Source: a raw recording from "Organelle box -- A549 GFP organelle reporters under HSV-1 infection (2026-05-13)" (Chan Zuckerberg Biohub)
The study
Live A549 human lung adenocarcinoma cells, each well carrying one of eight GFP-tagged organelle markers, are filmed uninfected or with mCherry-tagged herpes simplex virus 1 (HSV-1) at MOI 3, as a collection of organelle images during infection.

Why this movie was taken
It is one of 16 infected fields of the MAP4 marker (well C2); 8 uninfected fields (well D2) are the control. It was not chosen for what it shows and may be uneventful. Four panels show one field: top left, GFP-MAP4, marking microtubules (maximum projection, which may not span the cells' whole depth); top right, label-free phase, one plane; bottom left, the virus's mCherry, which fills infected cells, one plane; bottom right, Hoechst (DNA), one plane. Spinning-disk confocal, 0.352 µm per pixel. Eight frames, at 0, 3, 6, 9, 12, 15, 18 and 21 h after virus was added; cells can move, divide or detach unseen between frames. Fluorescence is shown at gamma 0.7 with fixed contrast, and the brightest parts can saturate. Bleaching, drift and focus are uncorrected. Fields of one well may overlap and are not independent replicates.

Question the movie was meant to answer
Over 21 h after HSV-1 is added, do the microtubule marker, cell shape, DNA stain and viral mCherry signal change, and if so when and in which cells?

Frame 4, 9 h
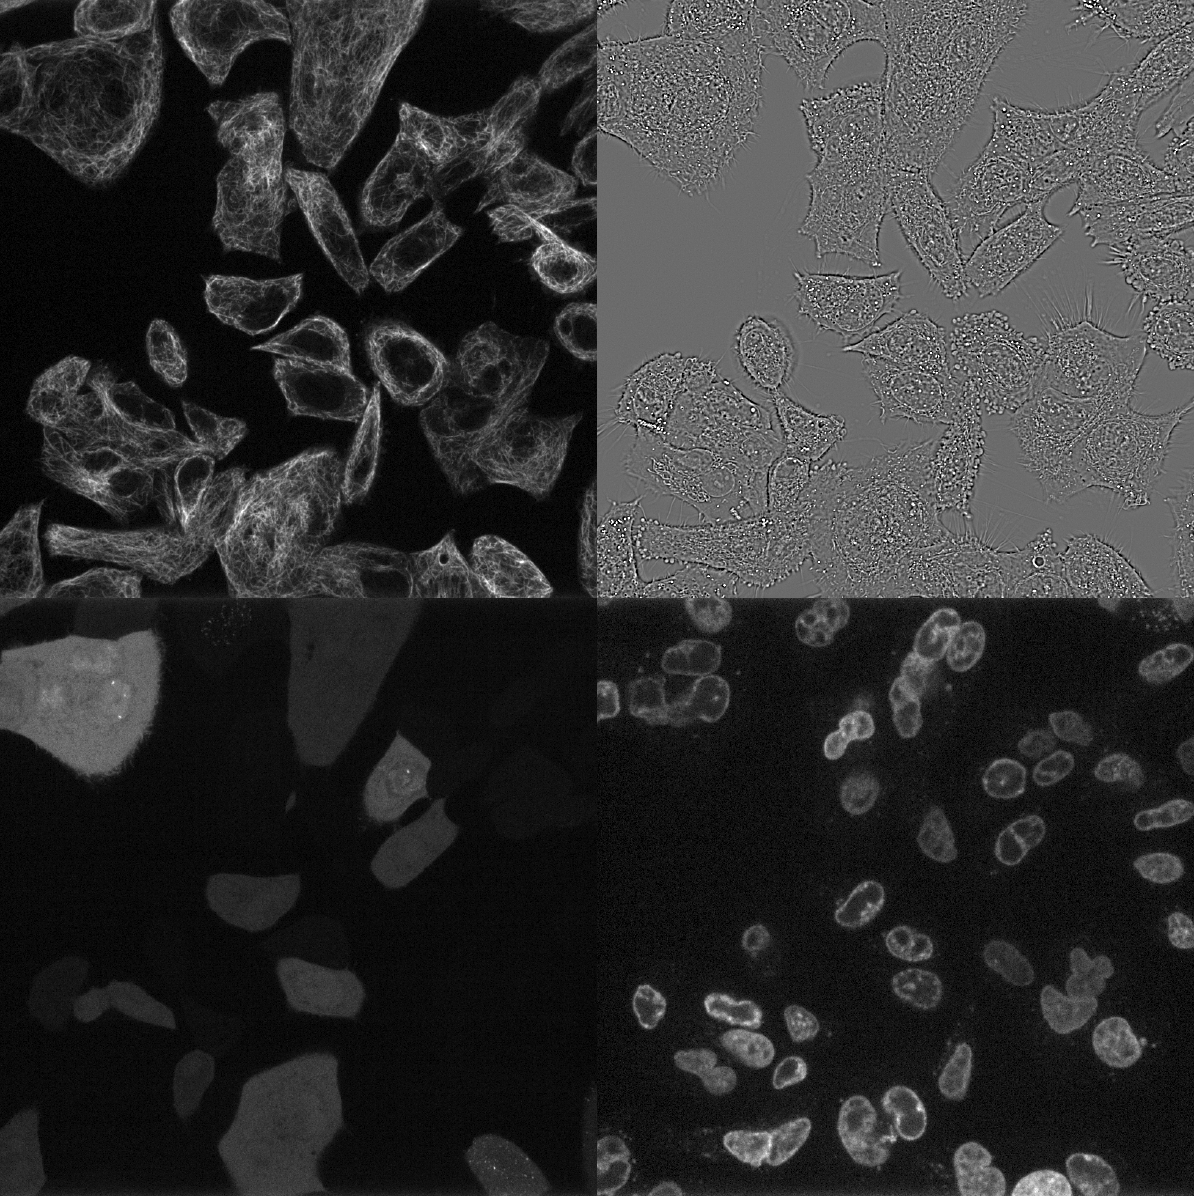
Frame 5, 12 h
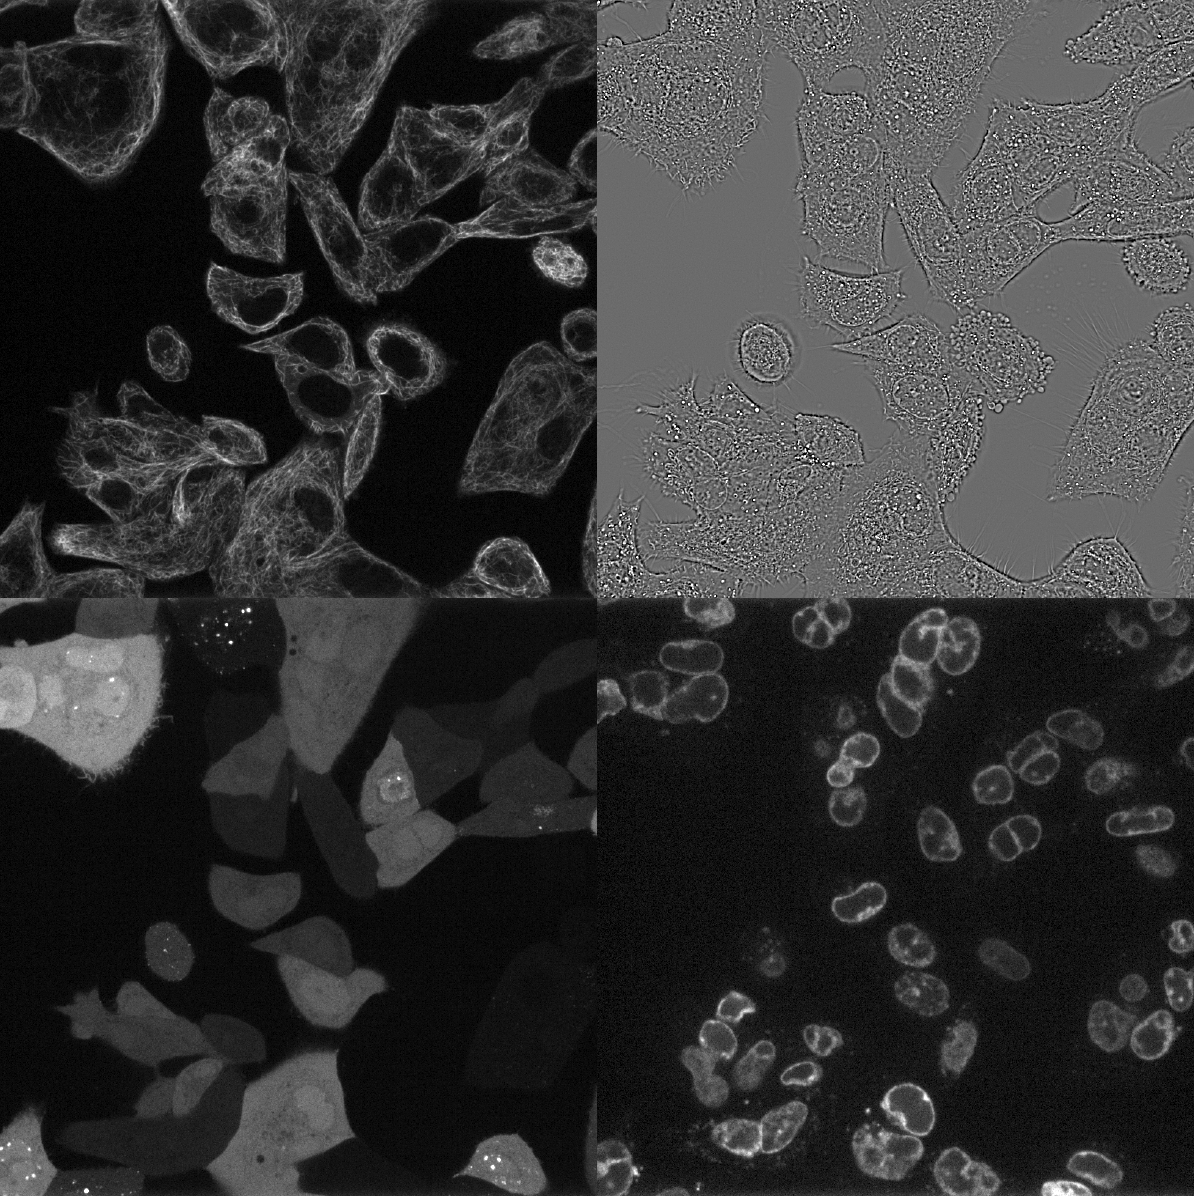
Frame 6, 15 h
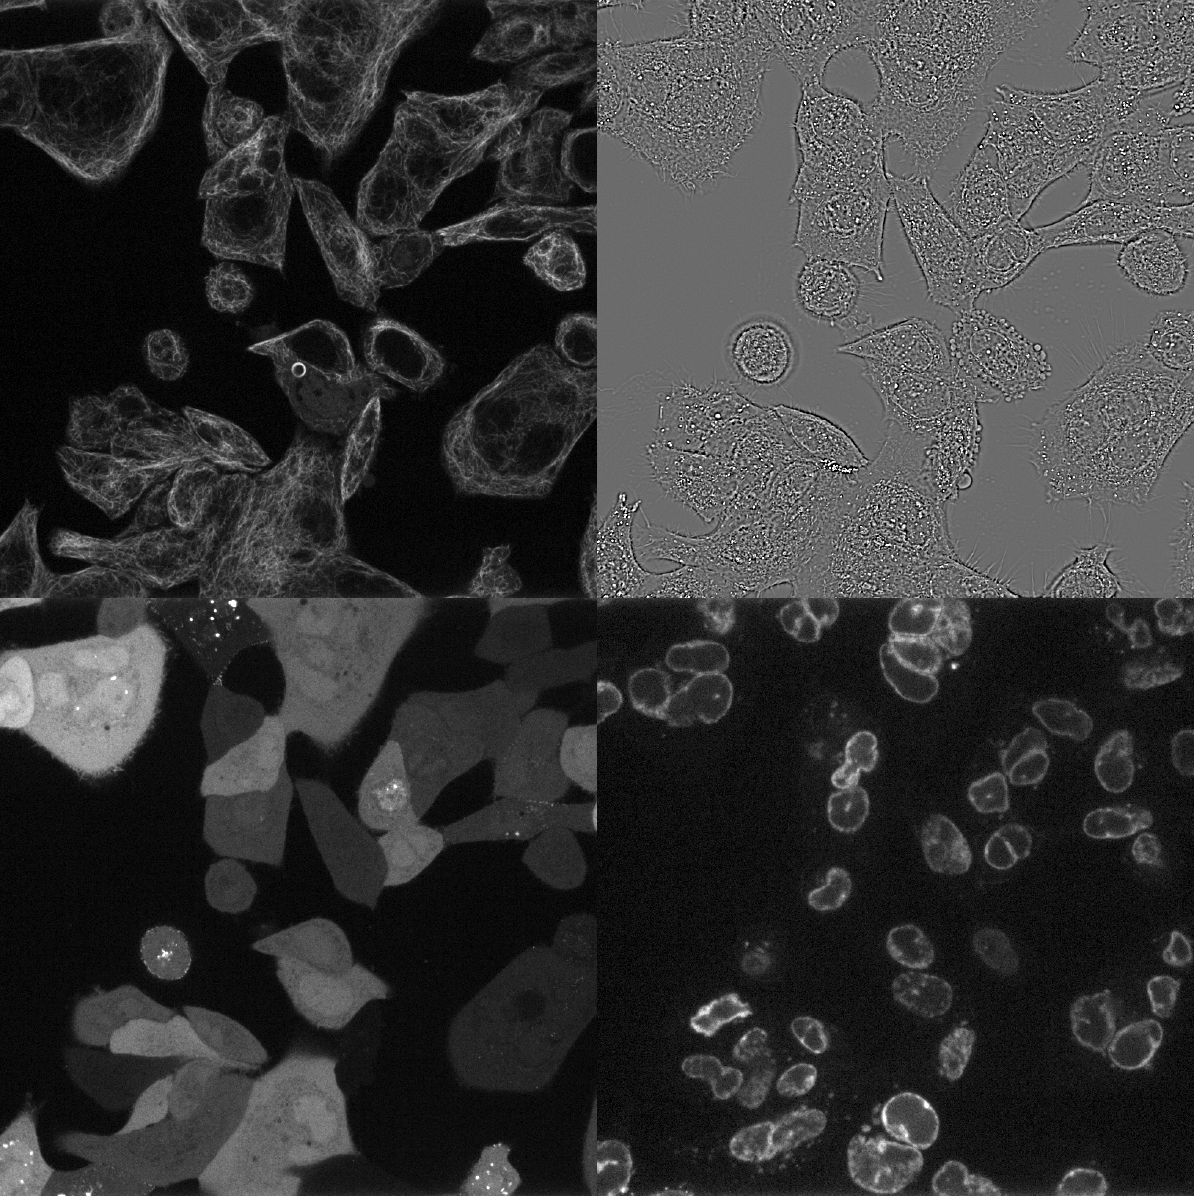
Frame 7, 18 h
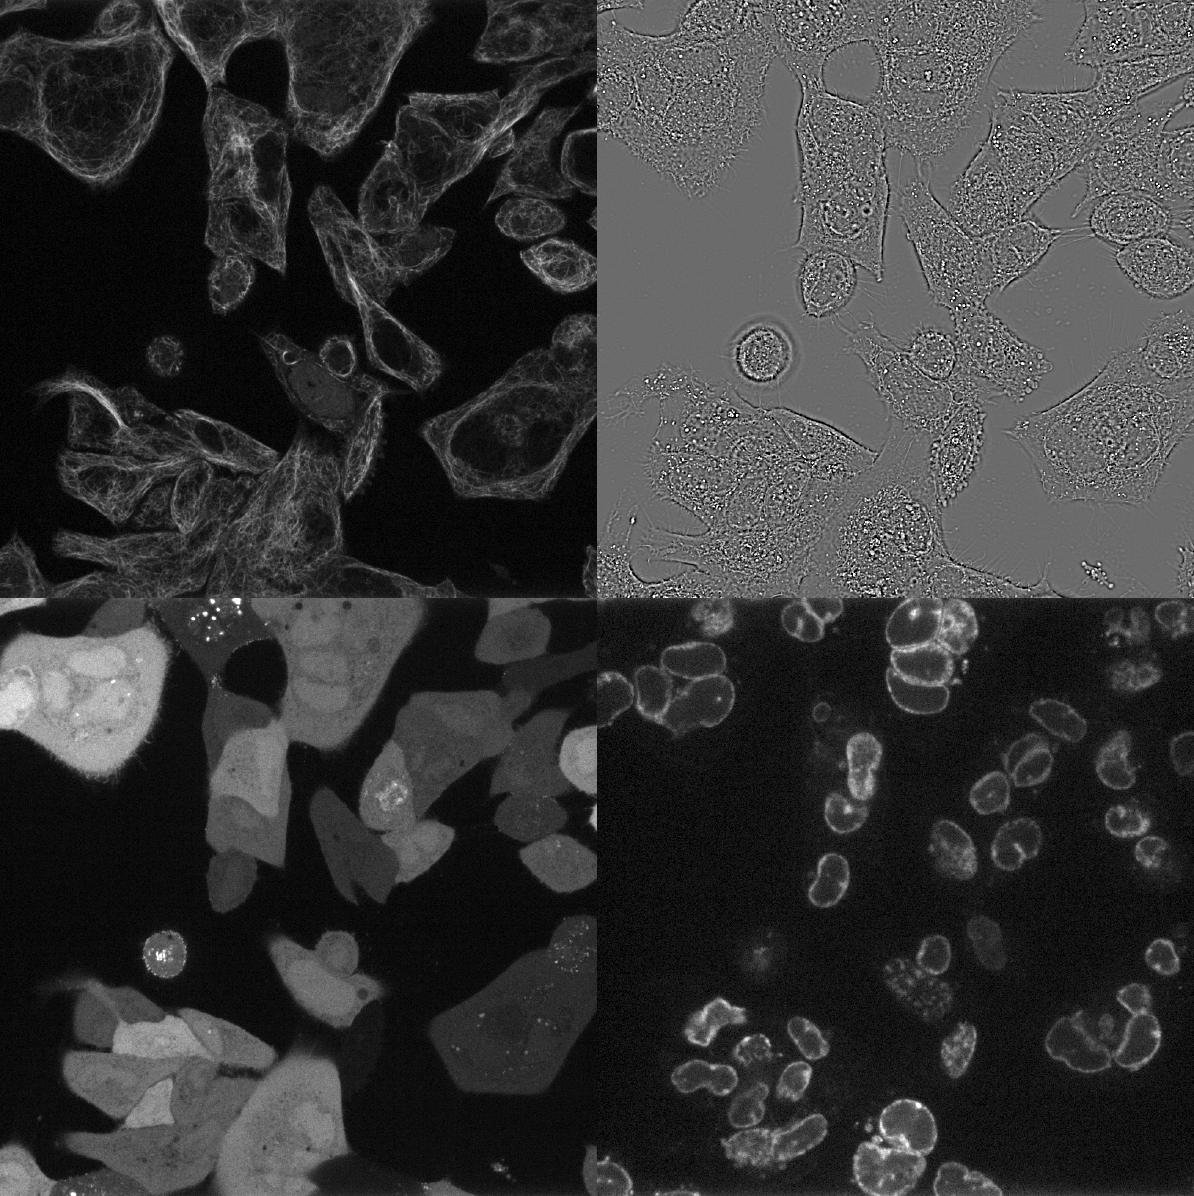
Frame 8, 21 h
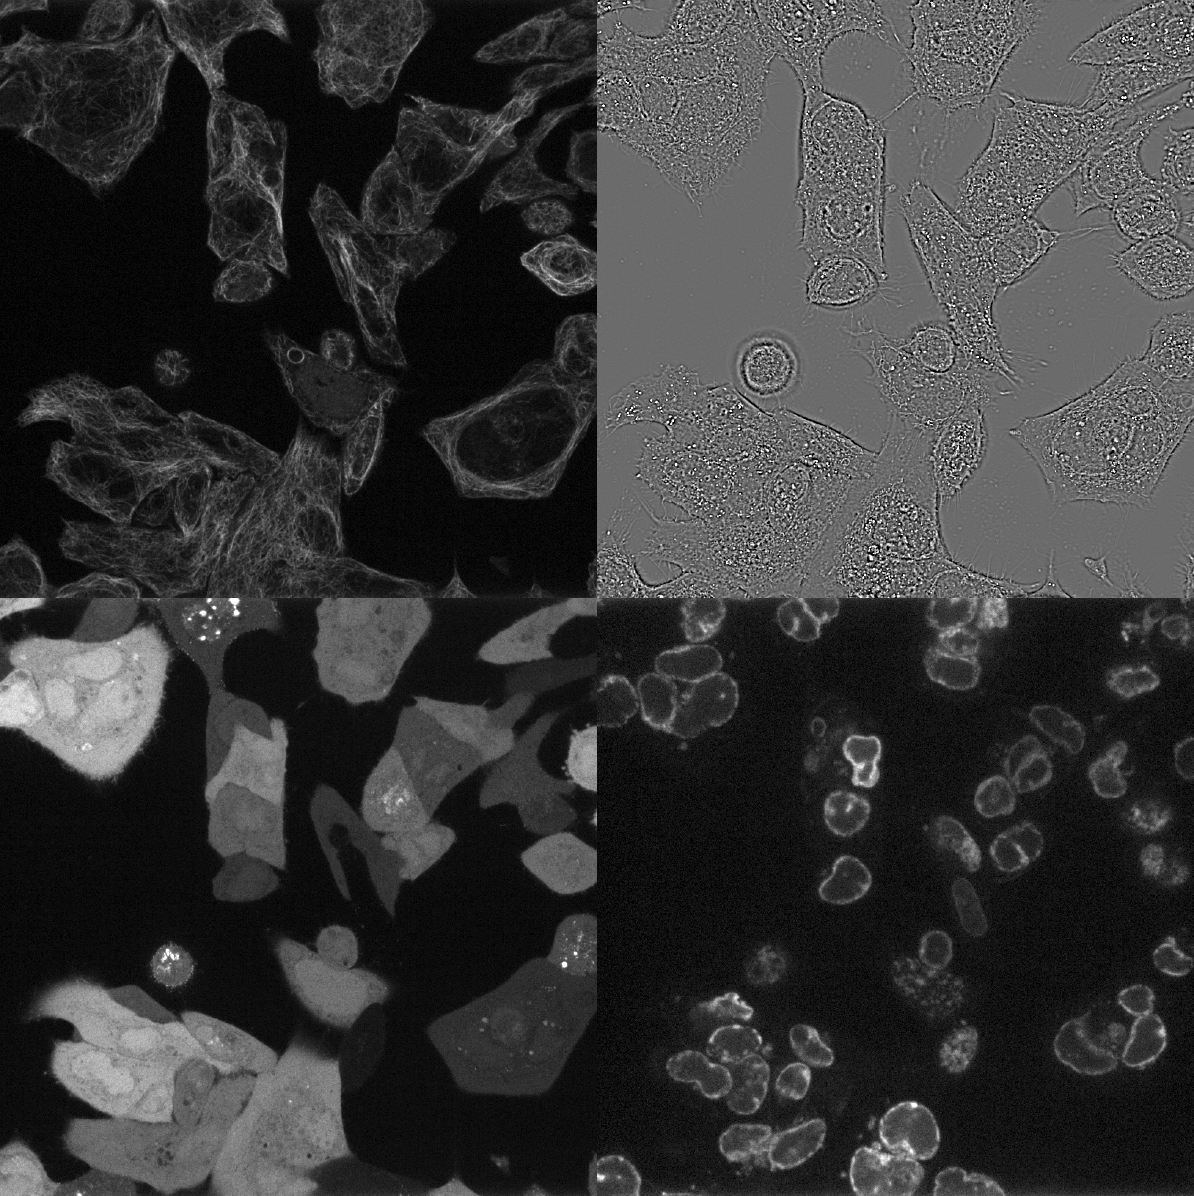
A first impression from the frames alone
One infected cell loses MAP4 filaments, then nuclear exclusion of MAP4, then its bounded nucleus, while staying spread and mCherry-positive. Seen: MAP4 is hazy in the cytoplasm but excluded from the nucleus at 12 h. It fills the nucleus at 15 h, and Hoechst is scattered specks at 18-21 h. Diffuse mCherry and a spread outline persist throughout. Known: HSV-1 ICP0 can dismantle microtubules, and infection impairs nuclear pores and envelope, in Vero cells. Inference: this ordered loss of compartments without lysis or rounding differs from ordinary death and from the margin-band cells. Alternatives are aberrant mitotic entry (diffuse MAP4, open envelope, dispersed chromatin) without rounding, or caspase-driven nuclear breakdown.

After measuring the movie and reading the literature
Microtubule protein enters nuclei late in herpes infection
In five infected lung cells, a microtubule protein normally kept out of the nucleus spread into it between 12 and 15 hours after herpes virus was added; in the cell first noticed, the nucleus kept its outline and microtubule filaments remained, and why this happens was not tested.

The cause cannot be tested here: no envelope, lamin, import or second cytoplasmic reporter was filmed. What can be shown is that MAP4 enters the nucleus in some late-infected cells.

A healthy A549 nucleus is a dark hole in the MAP4 image. In the chosen cell this holds to 12 h and fails by 15 h, nuclear MAP4 rising from 16 to 71. The fill is smooth and weakest where Hoechst is strongest (r 0.06 at 12 h, -0.73 at 15 h; displaced Hoechst averages -0.09, extreme -0.33). A maximum projection can lay cytoplasm over a nucleus, and did cause false hits elsewhere, but it should not leave gaps shaped like chromatin.

The reader's other two steps do not hold. Filaments are hazy at 15 h but visible at 12, 18 and 21 h. The nucleus stays bounded: MAP4 and mCherry outline a larger, sharp oval at 18-21 h. Only the Hoechst pattern breaks into specks, in this one cell.

Entry is seen in five clear cells in three of four infected fields: the index cell, a C_2_8 cell whose two adjoining nuclei fill together, and three in C_2_14, all between 12 and 15 h. The four others keep closed Hoechst rims. A sixth case is mixed. None was found in C_2_0, D_2_4, D_2_6 or an unnamed uninfected folder.

The counts are small. With edge nuclei removed, 3 of 97 dark-nucleus links in infected fields were confirmed by eye against 0 of 302 in controls, and 3 of 17 against 0 of 54 at 12-15 h. Two further infected hits were filaments or movement. The stricter tracker was not significant, 3/278 against 1/453 (p 0.16). Infected fields share one well, so association with infection is suggestive. Empty-area signal is flat at 12-15 h, so a frame-wide offset is excluded.

The best explanation, at about 0.5, is a nuclear barrier made permeable late in infection (inference). HSV-1 dilates pores and enlarges the nuclear surface in Vero cells by 16 h (PMC6584977), the nearest paper opened. The strong rival, about 0.35, is a change in MAP4 itself. mCherry, small enough to cross pores (established knowledge), does not decide. Microtubule dismantling by ICP0 (PMC2882321) fits poorly because filaments survive; mitosis and apoptosis are unlikely.

No paper accompanies the record, and ten searches of open titles and abstracts found no such report. What remains new is the rapid, live entry of MAP4, not its mechanism. A second cytoplasmic reporter with a lamin or import reporter, filmed every few minutes, would decide.

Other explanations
1. MAP4-specific change (phosphorylation, cleavage to a small GFP fragment, active import or retention): about 0.35. For: rapid; Hoechst rims closed. Not excluded by any measurement. Test not possible here: a second cytoplasmic reporter, or a blot for fragments.
2. Aberrant mitotic entry: about 0.05. Control mitoses show diffuse MAP4 but with a spindle or condensed chromosomes; filled nuclei have an oval boundary and no spindle. No mitotic marker.
3. Apoptosis or caspase-driven breakdown: about 0.06. For: specks in the index cell. Against: nucleus enlarges, cell stays spread at least 6 h, four other cells have no specks. No caspase marker.
4. Overlying cytoplasm in the maximum projection: about 0.03 for the clear cells. It does produce false hits: 2 of 5 hits in a check (main 6 h, C_2_8 12 h) and the control hit in a check. The clear cells differ by smooth texture and chromatin-shaped gaps.
5. Drift, focus, saturation, 15 h offset: about 0.01.

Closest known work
Nearest, opened: PMC6584977 (passages read). HSV-1 in Vero cells, MOI 5: pores dilate up to 400 nm at 16 hpi, pore number falls, nuclear surface enlarges, partly Us3-dependent. Same: timing, enlargement, plausible route. Differs: cell line; structural methods (electron and super-resolution microscopy); no cytoplasmic protein followed into nuclei in the passages read. Left as new: live, within-3-h MAP4 entry in single cells.
PMC2882321 (passages read): ICP0 dismantles microtubules in Vero cells into globular bodies. Differs: filaments persist here; no passage on MAP4 was returned.
PMC12666860 (passages read): review of viral effects on nuclear transport; no such entry in passages read.
PMC8706699 (word search only): only a reference list entry.
PMC5378911, PMC8673650 (not opened; abstracts): gaps and increased permissiveness in marginated chromatin late in infection, for capsids.
From memory, not opened: a report on pore gating in HSV-infected cells; search did not return it. It could bear directly on the barrier reading.

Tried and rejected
Against or uninformative, all reported:
- Nuclear/cytoplasmic ratio over all nuclei: confounded by overlying filaments and falling cytoplasmic signal; its smooth-fill fraction does not separate infected from control.
- Smooth-fill counts without a dark-to-filled link: controls score up to 5.
- Strict tracker: 3/278 dark links infected, 1/453 control; not significant.
- Hoechst-anticorrelation filter: missed the index cell, gave false hits in infected and control fields.
- Looser tracker, edge-free: 5/97 infected, 0/302 control, but 2 of the 5 are filaments or cell movement by eye; 3 kept. Its printed p of 0.0008 uses all 5 and is not relied on.
- The C_2_8 right-upper nucleus is mixed: already 36 at 12 h, r -0.69 at 15 h but +0.38 at 18 h; not counted.
- MAP4-Hoechst r weakens to -0.22 to -0.28 by 21 h in C_2_8 and C_2_14; the C_2_8 lower nucleus at 12 h has displaced r of -0.21.
- Checking by eye was not blind.

